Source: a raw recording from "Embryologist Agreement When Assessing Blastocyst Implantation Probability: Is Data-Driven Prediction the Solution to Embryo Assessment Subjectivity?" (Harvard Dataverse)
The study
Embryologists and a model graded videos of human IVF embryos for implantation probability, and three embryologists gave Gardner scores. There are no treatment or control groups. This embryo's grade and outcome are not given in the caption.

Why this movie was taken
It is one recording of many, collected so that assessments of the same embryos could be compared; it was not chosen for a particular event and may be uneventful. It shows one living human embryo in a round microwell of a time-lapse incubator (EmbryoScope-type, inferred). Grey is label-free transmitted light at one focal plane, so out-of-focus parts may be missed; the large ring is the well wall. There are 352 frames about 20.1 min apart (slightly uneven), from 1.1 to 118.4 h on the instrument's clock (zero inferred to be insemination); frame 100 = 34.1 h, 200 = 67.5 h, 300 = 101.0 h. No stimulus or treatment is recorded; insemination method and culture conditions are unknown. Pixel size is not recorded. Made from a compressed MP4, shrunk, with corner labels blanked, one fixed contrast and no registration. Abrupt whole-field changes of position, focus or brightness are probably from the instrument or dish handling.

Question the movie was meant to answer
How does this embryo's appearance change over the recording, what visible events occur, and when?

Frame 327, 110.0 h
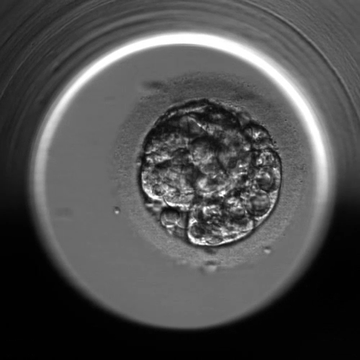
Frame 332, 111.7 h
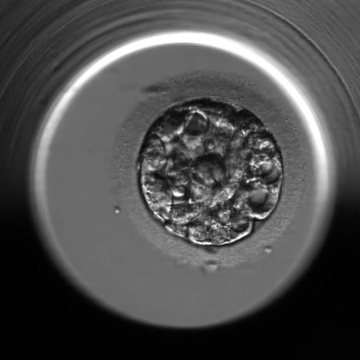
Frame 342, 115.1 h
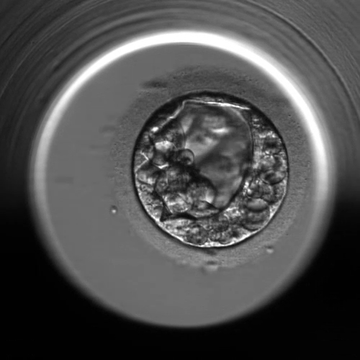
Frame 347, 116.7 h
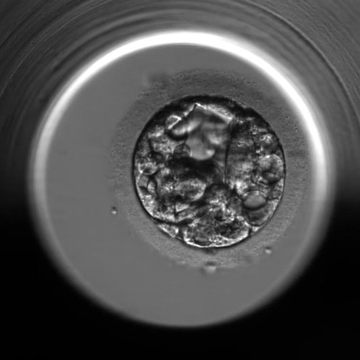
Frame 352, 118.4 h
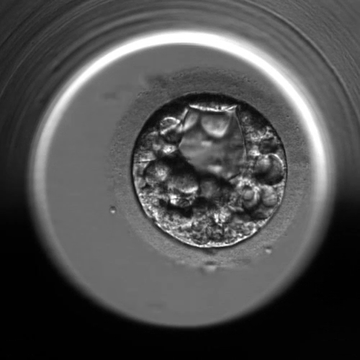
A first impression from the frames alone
Vesicles in excluded cells coarsen into large smooth bodies around the time the embryo cavitates. Seen: small bodies appear at 96.0-96.3 h where the lower-right cell meets the main mass, fill it by 102.7 h, and are succeeded by fewer, larger round bodies by 110-111.7 h, just before the cavity opens. They persist through collapse. Established: in mouse work, cleavage-arrested or isolated blastomeres can still accumulate fluid in vacuole-like compartments on roughly the normal schedule. Inference: these cells may be running the same fluid-transport programme without shared tight junctions, and so filling internal lumens rather than simply degenerating. Persistence during collapse would fit compartments not connected to the blastocoel.

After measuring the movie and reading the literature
Left-out embryo cell grows large internal bubbles
In one human IVF embryo, one cell left outside the main ball filled with small bubble-like bodies that became fewer and larger shortly before the embryo's own cavity opened; five other outside cells measured did not do this, and the cause is unknown.

The tests that could settle the cause, a focal stack and nuclear, lysosomal, death and pump markers, could not be run. The repeat test came out against a general rule: of six excluded cells measured in three movies, one coarsened.

That one cell is striking. It lies outside the main mass, against the right wall of the zona. Its cytoplasm is evenly granular until frame 284; small bodies appear at frame 286, about 96 h, and fill it by about 102 h. By frames 328-332 (110-112 h) they have given way to fewer, larger bodies, one about 26 px wide, roughly 20 um on an assumed scale. Feature scale falls from 2.87 to 2.02, then rises to 3.84, while blank zona stays near 1.9. The rise is the largest of 138 discs across the embryo, and none of 230 discs in two other embryos matches it, though the place was chosen after seeing it.

The clear cavity appears at frames 334-338, 1.5-3 h after the large body. The body keeps its width through the first collapse frames, then deforms. Other measurements weaken a simple link with cavitation. Bodies begin 16 h before the cavity. Two bodies near 17 px are followed by four of about 13 px. The bottom excluded cell is vesicular by 85-91 h and does not coarsen.

Could imaging have made this? Focus shifted slightly at onset, but was stable at sampled frames during coarsening. A single plane adds overlap of fragments, and rotation of this cell could change which bodies are in view. Shrinking and compression blur small bodies but should not produce a 26 px one.

The first reader's idea has a direct precedent: undivided or fused mouse embryos inflate large internal vacuoles on schedule. Yet vacuolated human cells that stay out of compaction are common and regarded as abnormal, and excluded cells often lack chromosomes. Lysosomal acidification and cavitation are linked in human blastoids, so the readings may overlap. I give abnormal or degenerative vacuolation about 45%, an autonomous fluid programme about 25%, overlapping small cells or fragments 15%, imaging 10% and other causes 5%.

The dataset record does not mention it; the paper was unavailable. What remains new is the frame-by-frame timing of coarsening in one human excluded cell. The observation stands for that cell; the mechanism is untested.

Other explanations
1. Autonomous fluid-transport programme in this cell, about 25%. For: last step 1.5-3 h before the visible cavity, persistence through the first collapse frames, mouse precedent (PMC8096435). Against: 1 of 6 cells, bodies start 16 h early, diameters not monotonic, one embryo, so the timing may be coincidence. Two 13.4 px spheres merging would give about 17 px; 23-26 px might mean fluid gain, but it comes from one plane with unproved merging.
2. Small cells or fragments overlapping in projection, about 15%. For: a heavily fragmented embryo, body number changes. Against: bodies arise within one homogeneous outline and one is later rimmed by cytoplasm.
3. Focus or rotation as the main cause of apparent coarsening, about 10%. Focus is stable at sampled frames 292-340 and 0 of 137 other grid discs here reach 1.7, but rotation of this cell alone would evade both checks and probably shaped the 314-321 reversal.
4. Other, about 5%: for example, a nucleus is unlikely (about 20 um and several bodies).
Not exclusive with these: by about 336 the cell may have been taken into the blastocyst wall, so 'excluded' is uncertain at the end.

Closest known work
Nearest, PMC8096435 (opened): mouse Myh9;Myh10 mutants that never divide, and wild-type embryos fused to one cell, form large fluid-filled vacuoles on the blastocyst schedule; the mutant vacuole membranes carry ATP1A1 and AQP3. Same: many vacuole-like bodies becoming large near cavitation. Differs: whole embryo as one cell, mouse, markers tested.

PMC9627164 (opened): human time-lapse; 796 of 5,703 embryos had vacuoles first seen on days 3-4; in 480 of 600 reaching compaction the vacuolated cells stayed out or were extruded; largest vacuoles 5-86 um. Same: vacuolated excluded human cells of similar size. Differs: vacuoles come earlier, and the passages read do not relate their enlargement to cavitation.

PMC13287814 (opened): human blastoids with V-ATPase-dependent vacuoles and cavitation; inhibition affected human embryo cavitation. Suggests lysosomal and fluid readings may overlap.
PMC6912163 (opened): mouse vesicles secreted between cells at lumen onset; here bodies seem to stay inside.
PMC5575028 (opened): chromosome loss in excluded human cells; no vacuole passage returned.

Left as new: frame-by-frame timing of coarsening in one human excluded cell relative to cavity opening, n = 1.

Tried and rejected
First drift script failed, redone. Automatic ellipse refinement often hit its limits and is not used as measurement. Outer-radius fitting was too coarse, so vacuole and blastocoel growth rates were not compared. Two-to-one merging cannot be proved at 20 min in one plane. Raw, unshrunk, multi-plane data were not available. Ten searches of an open subset found no paper on this timing in human excluded cells; weak evidence of absence. The earlier claim of repetition as a property of 'excluded cells' was tested and rejected.

